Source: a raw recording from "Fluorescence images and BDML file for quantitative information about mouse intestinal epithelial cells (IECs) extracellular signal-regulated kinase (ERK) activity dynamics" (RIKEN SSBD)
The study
ERK activity was imaged in mouse small-intestinal epithelium, in a living mouse and in organoids, with the nuclear FRET sensor EKAREV-NLS. Organoids were filmed for a 5-frame baseline and then for 30 frames after TPA, EGF or a kinase inhibitor. Only part of the study is available.

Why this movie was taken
It is the post-addition run for 1 µM TPA (a phorbol ester) on an organoid in Matrigel with EGF/Noggin/R-spondin medium. TPA was added at about time 0; the exact delay is unknown, and no baseline is included in this file. Left, grey: sensor brightness (CFP+FRET), showing nuclei. Middle: FRET/CFP ratio, blue (0.82, lower ERK activity) through cyan, green and yellow to red (1.88, higher), dimmed by brightness; the range is specific to this movie. Right: transmitted light, one plane. Two-photon, 840 nm; maximum projection of 3 planes 5 µm apart, ratio from the brightest plane. 30 frames, 60 s apart, 0 to 29 min; 0.636 µm/pixel, downsized. Drift is not corrected, channel order is inferred, and colour outside nuclei does not report ERK.

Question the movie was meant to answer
Does nuclear ERK activity change after TPA is added, and if so when and in which parts of the organoid?

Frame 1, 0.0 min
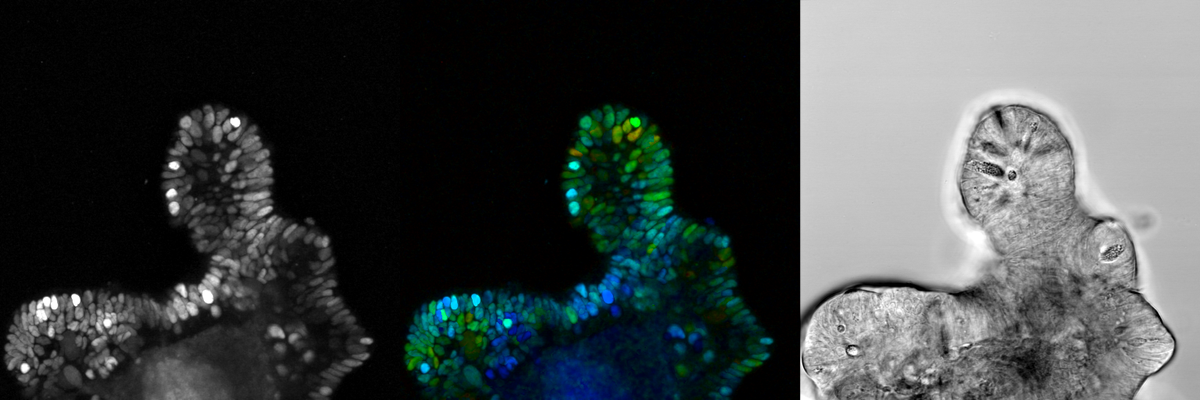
This is a mouse small-intestinal organoid: a single-layered epithelium folded into crypt-like buds around a central, villus-like body. Elongated nuclei stand side by side around the upright bud, as expected of a columnar epithelium. In such organoids, buds normally house Lgr5 stem cells, Paneth cells and dividing progenitors, while differentiating cells move toward the body and are eventually shed into the lumen. The dark, hazy core of the body is probably that shed material, and its weak signal does not report ERK.

EGF in the medium normally drives EGFR–Ras–Raf–MEK–ERK signalling. When ERK phosphorylates EKAREV-NLS, the sensor folds and its FRET/CFP ratio rises. TPA mimics diacylglycerol, activating PKC and, where expressed, RasGRPs, so it can feed Ras–Raf below the EGF receptor. The test is whether every cell can respond or only some regions.

At this moment ERK activity is uneven: ratios are intermediate through much of the upright bud, highest in a few cells near its tip, and lower in the neck and the wall of the body. Neighbouring cells also differ, and the brightest sensor nuclei are not those with the highest ratios, so expression alone does not explain the pattern. Without a baseline, this may be resting activity or the start of a response.

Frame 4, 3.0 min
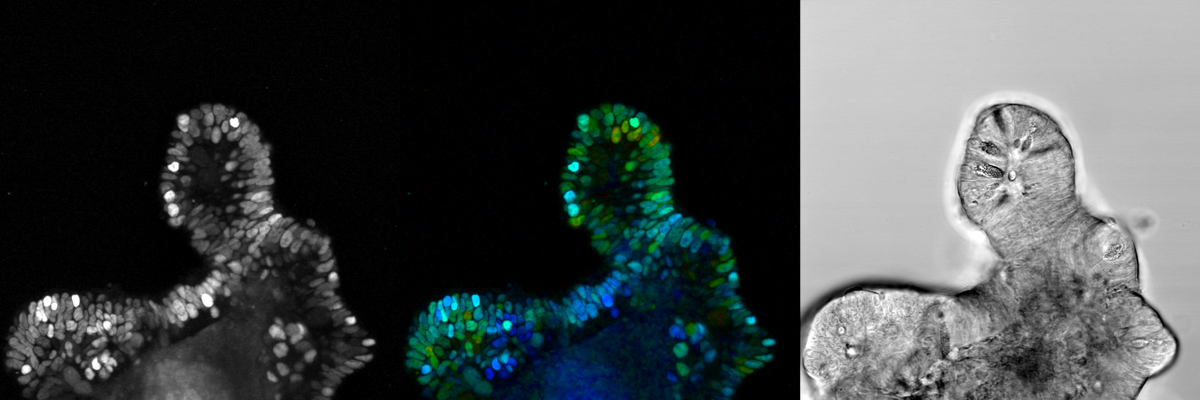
The epithelium has not yet visibly responded to TPA. Over these three minutes the ERK pattern holds: the few most active cells still sit near the tip of the upright bud, its flanks stay intermediate, and the neck and adjoining body wall stay low. Neighbouring cells still differ, so no shared rise has overridden their individual states. This makes the first pattern more likely to be resting activity, perhaps set by EGF-receptor signalling, than an early response, though a rise before filming began cannot be excluded.

A short lag is plausible: TPA must diffuse through the Matrigel and enter cells, and then PKC must act through Raf and MEK before nuclear ERK phosphorylates the sensor.

More rounded nuclei now appear inside the body because the focal plane shifted, so changes there are not ERK events. Dark, granular cells around the bud lumen are probably Paneth cells, and they show no clear secretion.

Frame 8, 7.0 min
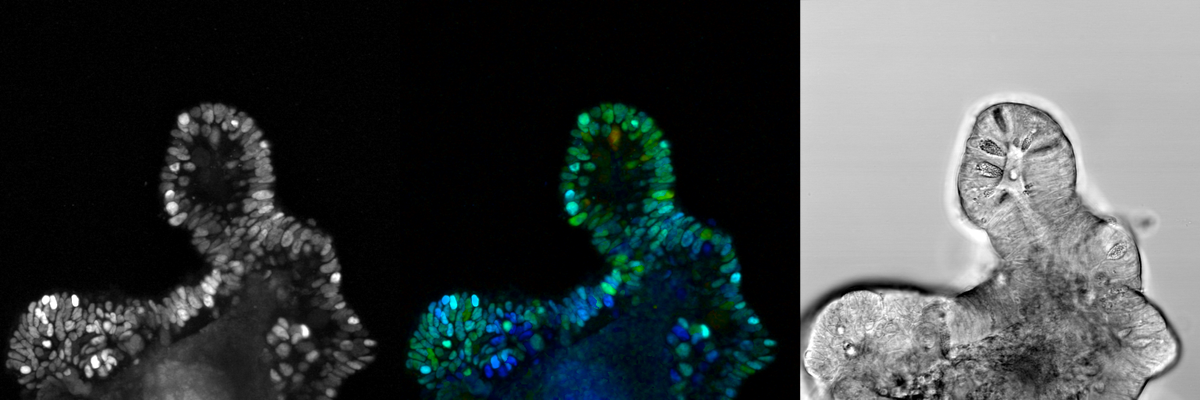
A small group of epithelial cells, where the upright bud's neck meets the wall leading to the other bud, switches ERK on in a brief local pulse. Several nuclei there rise from low ratios by 4 min, are highest around 5–6 min and are already falling by 7 min, while cells directly beside them stay low. Pulses like this are known in intestinal epithelium without TPA and are linked to EGFR signalling. This one may be spontaneous, or TPA may have promoted it by releasing EGFR ligands; one pulse cannot separate these.

A uniform PKC-driven rise is still absent. One cell at the bud tip climbs further, but by 7 min its sensor dims and begins to spread beyond the nucleus toward the lumen, as expected when a progenitor enters mitosis and its nuclear envelope opens. Its high ratio may therefore partly report CDK1, which can affect EKAREV (PMC7615346), and is not safe evidence of ERK. Several tip neighbours fall, as do many cells in the other bud; slight refocusing may contribute.

The upright bud's lumen looks clearer and wider, and nearby granular cells look paler. Fluid or Paneth-cell secretion may be starting, but a focus shift could look similar.

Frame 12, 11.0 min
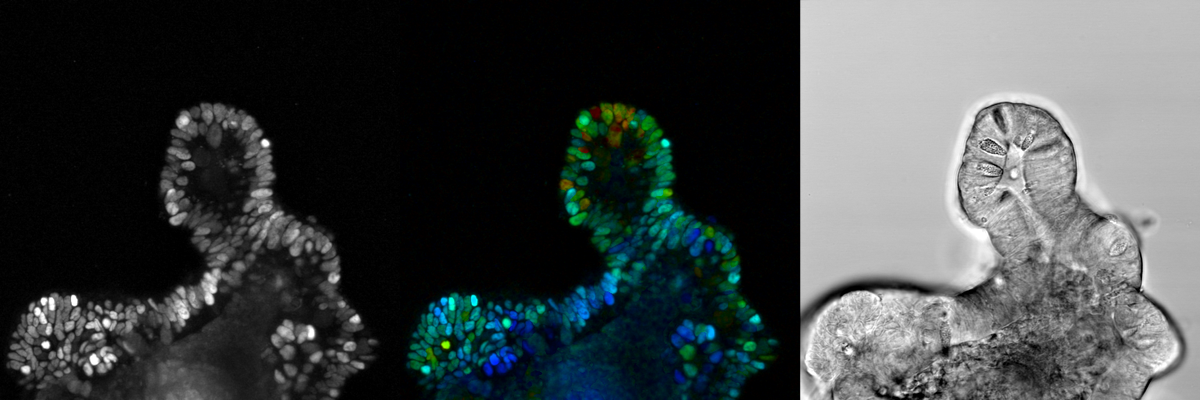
The bud's epithelium is now raising ERK activity, in scattered cells first and then in a cluster at the tip. A cell low on one flank climbs from 7 to 9 min but is already easing by 11 min, so it behaves like another short pulse. Cells on the opposite flank follow by 9–10 min, and between 10 and 11 min several adjacent tip cells reach the highest ratios so far. Sensor brightness and nuclear positions barely change in these cells, so refocusing is an unlikely cause. The separate luminal tip cell is an exception: its sensor now fills the whole cell at about half its earlier brightness, consistent with mitosis, so its high ratio does not count toward the ERK rise.

The local pulse at the neck–body junction has ended, with its cells low again. The neck and body wall stay mostly low, and in the other bud only an isolated cell clearly rises. This spreading rise is the first plausible TPA response, probably through PKC and perhaps RasGRP1, which is reported in normal intestinal epithelial cells (PMC13406350). The tip's higher starting activity may put it closer to threshold, but released EGFR ligands or a spontaneous pulse remain possible.

The granular, probable Paneth cells keep their granules, and the lumen changes little, giving no further support for secretion.

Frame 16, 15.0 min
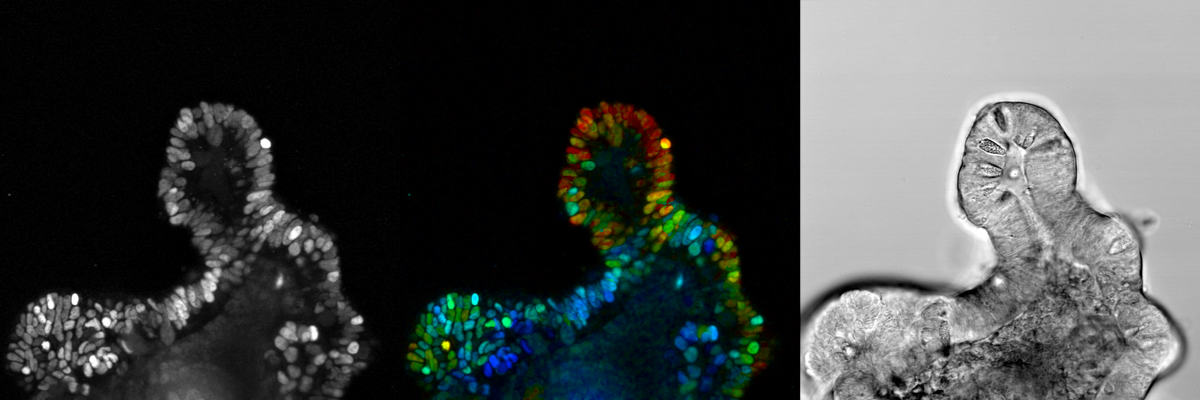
The upright bud now mounts a strong, broad ERK response, which supports TPA action over another brief pulse. Activity intensifies in the tip cluster at 12 min, then climbs along both flanks at 13-14 min. By 15 min it is high down to the base, with some neck cells also raised, while sensor brightness stays nearly steady. Most responding cells keep rising or stay high, unlike the earlier pulse, which faded within minutes.

The outer body wall on the far side from the other bud also rises from 12-13 min, although low cells at the shoulder separate it from the bud. A single wave passing from cell to cell therefore does not fit well. A shared PKC-Raf-MEK drive with local delays is more likely, perhaps amplified by released EGFR ligands.

The wall between the buds stays low, and the other bud rises only modestly, mainly at its outer end. Bud identity alone thus does not set timing; uneven TPA access or differing PKC, RasGRP or phosphatase levels could. Scattered low cells within responding areas point to cell-specific differences too.

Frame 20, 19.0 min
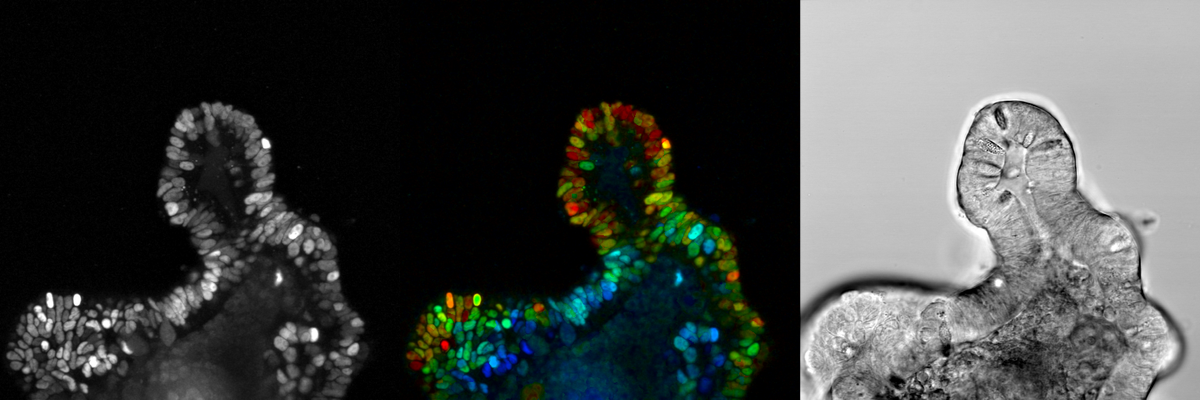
The ERK response now takes hold in the second bud, while part of the first passes its peak. Cells at the second bud's outer end keep climbing and those along its outer edge join steeply from 16 min; both are high by 18–19 min. One isolated cell near its base rises from 15 to 17 min beside neighbours that stay low. The earlier "modest" response there was therefore mostly a delay, although its inner cells remain low.

In the upright bud, the tip and one flank ease slightly by 18–19 min, while the opposite flank keeps edging up and a low cell near its base switches on between 16 and 18 min. Shoulder cells rise moderately, and the wall between the buds has only just begun to rise. Staggered timing fits a shared PKC–Raf–MEK drive meeting different cell thresholds, with the easing probably reflecting ERK feedback on Raf or phosphatases.

Some granular, probable Paneth cells look slimmer and paler around a clearer lumen, while others at the tip and lower flank become more sharply granular in the same minutes. A small focus shift explains this better than secretion.

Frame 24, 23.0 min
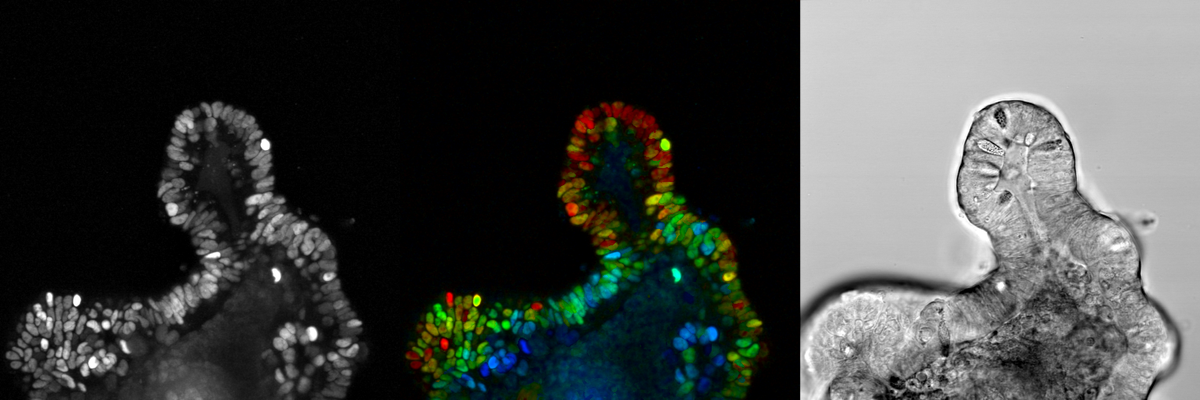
The ERK response now spreads into the regions that had lagged, while the upright bud sustains it and regains strength at the tip, so the easing seen earlier was not a general shutdown. From 20 min, tip and upper-flank cells merge into a nearly continuous cap at the top of the measured range, which persists to 23 min, and cells toward the neck stay raised. One very bright flank cell falls steadily after 20 min beside active neighbours, so cells still switch off individually.

The wall between the buds, flat until about 18 min, now climbs steadily from low toward intermediate. In the second bud, cells in its middle also rise to intermediate ratios, outer cells stay high, and the isolated cell near its base dips to 21 min and rebounds by 23 min; only the innermost cells remain clearly low. Continued PKC activation probably balances feedback and phosphatases differently in each cell, because TPA is cleared slowly compared with natural diacylglycerol.

Several probable Paneth cells are granule-filled, but one on a flank stays pale, so the changes in these cells look more like refocusing than secretion. This focus change may also affect which nuclei are sampled.

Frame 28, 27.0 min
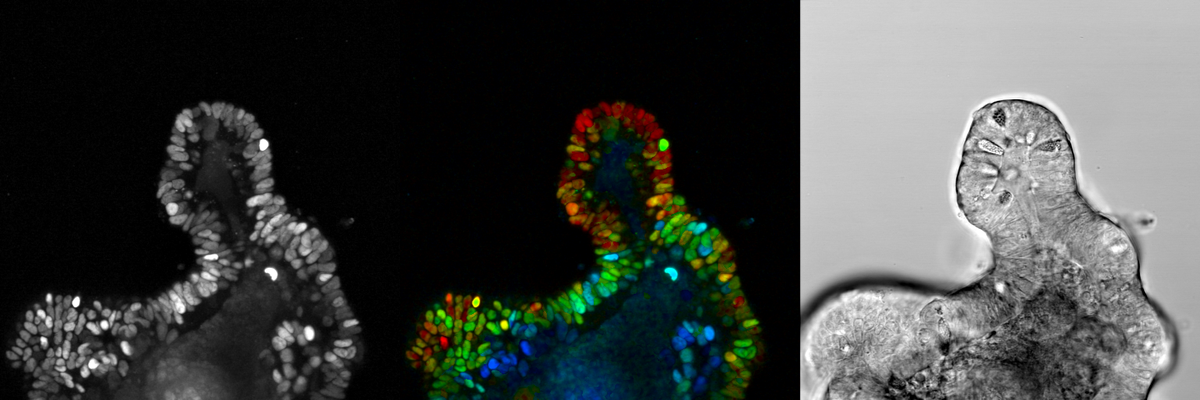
The organoid holds a sustained but regionally split ERK state, with its late-responding wall still catching up. Tip and upper-flank cells of the upright bud keep a nearly continuous high-ratio cap through 27 min, and many cells lower on the flanks stay raised or edge higher. The very bright flank cell keeps drifting down beside active neighbours, supporting cell-by-cell control.

The wall between the buds continues its climb to intermediate ratios, including cells at the neck–body junction that had pulsed earlier. The shoulder and outer body wall hold near their plateaus. In the second bud, the outer end and edge stay high although single cells waver, a cell farther in climbs by 27 min, and the innermost cells remain low. Persistent PKC drive is probably being balanced against ERK feedback and phosphatases. The low cells could instead lack sufficient PKC or RasGRP, or have received less TPA.

Probable Paneth cells keep their granules, so mass secretion still has no support. Slight refocusing makes the smallest ratio changes uncertain.

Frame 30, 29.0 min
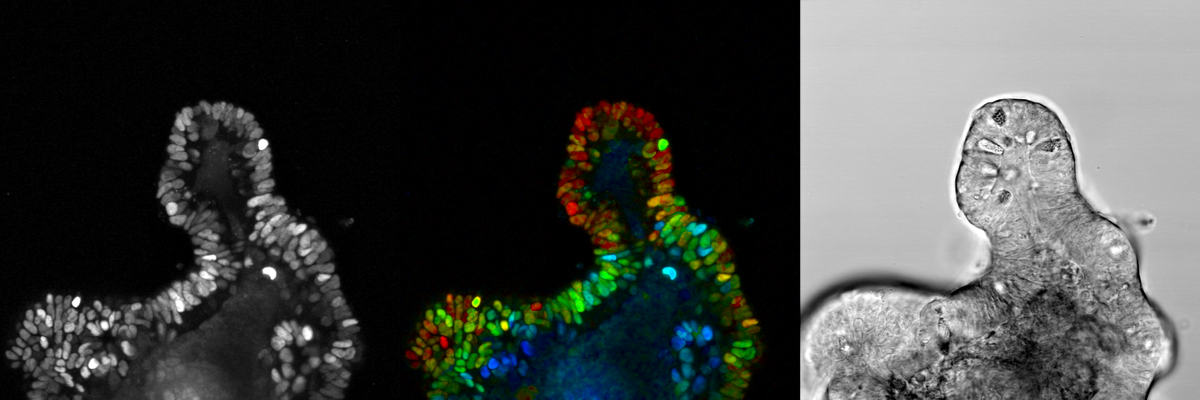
The organoid ends the recording with ERK activation sustained but still regional, with no general return to low activity. The upright bud keeps its high-ratio tip and upper flanks. One bright cell near the base of a flank, active since about 18 min, strengthens again from 27 to 29 min, so responding cells fluctuate rather than lock at one level. The very bright flank cell has nearly levelled off at an intermediate ratio. The wall between the buds is still climbing and is now clearly intermediate, so its response is late and slow rather than absent, while the second bud stays mixed and its innermost cells remain low.

Over the whole movie, nuclear ERK rises clearly from about 10–15 min, first at the upright bud's tip, then within a few minutes along its flanks and in the outer body wall. The second bud's outer end follows from about 14 min, and its middle and the wall between the buds from about 18 min. The persistence fits lasting PKC activation, limited cell by cell by feedback and phosphatases. Without a baseline or vehicle control, however, TPA remains the probable rather than proven cause, and direct PKC signalling cannot be separated from released EGFR ligands.

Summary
In this intestinal organoid, a columnar epithelium forms crypt-like buds around a central body. Cells sense growth signals through Ras–Raf–MEK–ERK, and TPA can feed this pathway through PKC and perhaps RasGRPs. At 0 min ERK activity is already uneven, with the highest ratios in a few cells near the upright bud's tip. It changes little by 3 min. At about 4–7 min a small group at the neck–body junction makes a brief pulse, and a luminal tip cell probably enters mitosis. From 8–11 min scattered bud cells, then a tip cluster, raise ERK. By 15 min most of the upright bud is high, and the outer body wall has joined. The second bud's outer end rises from about 14 min and its outer edge from 16 min. From about 18 min the second bud's middle and the wall between the buds climb to intermediate ratios, and the wall is still rising at 29 min. The upright bud's tip stays high to 29 min, while single cells ease or fluctuate. Lasting PKC drive, balanced cell by cell by feedback and phosphatases, would probably produce this staggered, sustained state.

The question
Partly answered. Nuclear ERK activity clearly rises after TPA addition: the upright bud is mostly low to intermediate at 7 min (ratio about 1.2), strongly active by 15 min (about 1.6–1.8) and still active at 23 and 29 min, when much of its tip is at the top of the measured range. The outer body wall is raised by 15 min, and the second bud's outer cells are high from 18 min to the end. The wall between the buds stays flat until about 18 min, then rises from about 1.0 to 1.3. The second bud's innermost cells stay near 0.9. The movie does not prove that TPA caused the rise, because it has no baseline or vehicle control, and the delay from addition is uncertain. Untreated organoids from the same study, filmed for 4 min, show single nuclei changing ratio within minutes, so isolated pulses are weak evidence; the broad, lasting rise is stronger. Small focus shifts limit tracking of single cells, but cannot easily explain so broad a rise.

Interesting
First, the innermost cells of the second bud and most of a rounded cell group inside the far body wall stay low to 29 min beside responding cells. They may lack PKC or RasGRP, have strong phosphatase activity or receive less TPA. In other mouse intestinal organoids, differentiated enterocytes resist ERK activation by oncogenic KRAS, with DUSP phosphatases as candidate brakes (PMC6606648). The pattern is fairly certain, though depth could bias ratios; the cause is unknown. Cell-type and PKC staining after imaging, plus an EGF challenge, would help.

Second, the early neck–body pulse fades within minutes, unlike the later sustained response. It may reflect local EGFR ligand release. I am confident of the pulse but not its cause; vehicle controls and EGFR or ADAM17 inhibitors, with and without TPA, would test this.

Third, a bright, low-ratio object appears inside the body near the upright bud's base from about 11–12 min, brightens by 16 min and becomes crescent-shaped by 29 min. It could be a shed, dying cell with a condensed nucleus, but this is tentative because focus changes. Full z-stacks with a caspase reporter and membrane label would test it.

Fourth, the luminal tip cell's sensor spreads through the whole cell at 7–9 min and dims by about half, as expected when the nuclear envelope opens in mitosis. Its high ratio may partly report CDK1, which can affect EKAREV (PMC7615346). No division is seen, so mitosis is probable only; a chromatin marker would settle it.

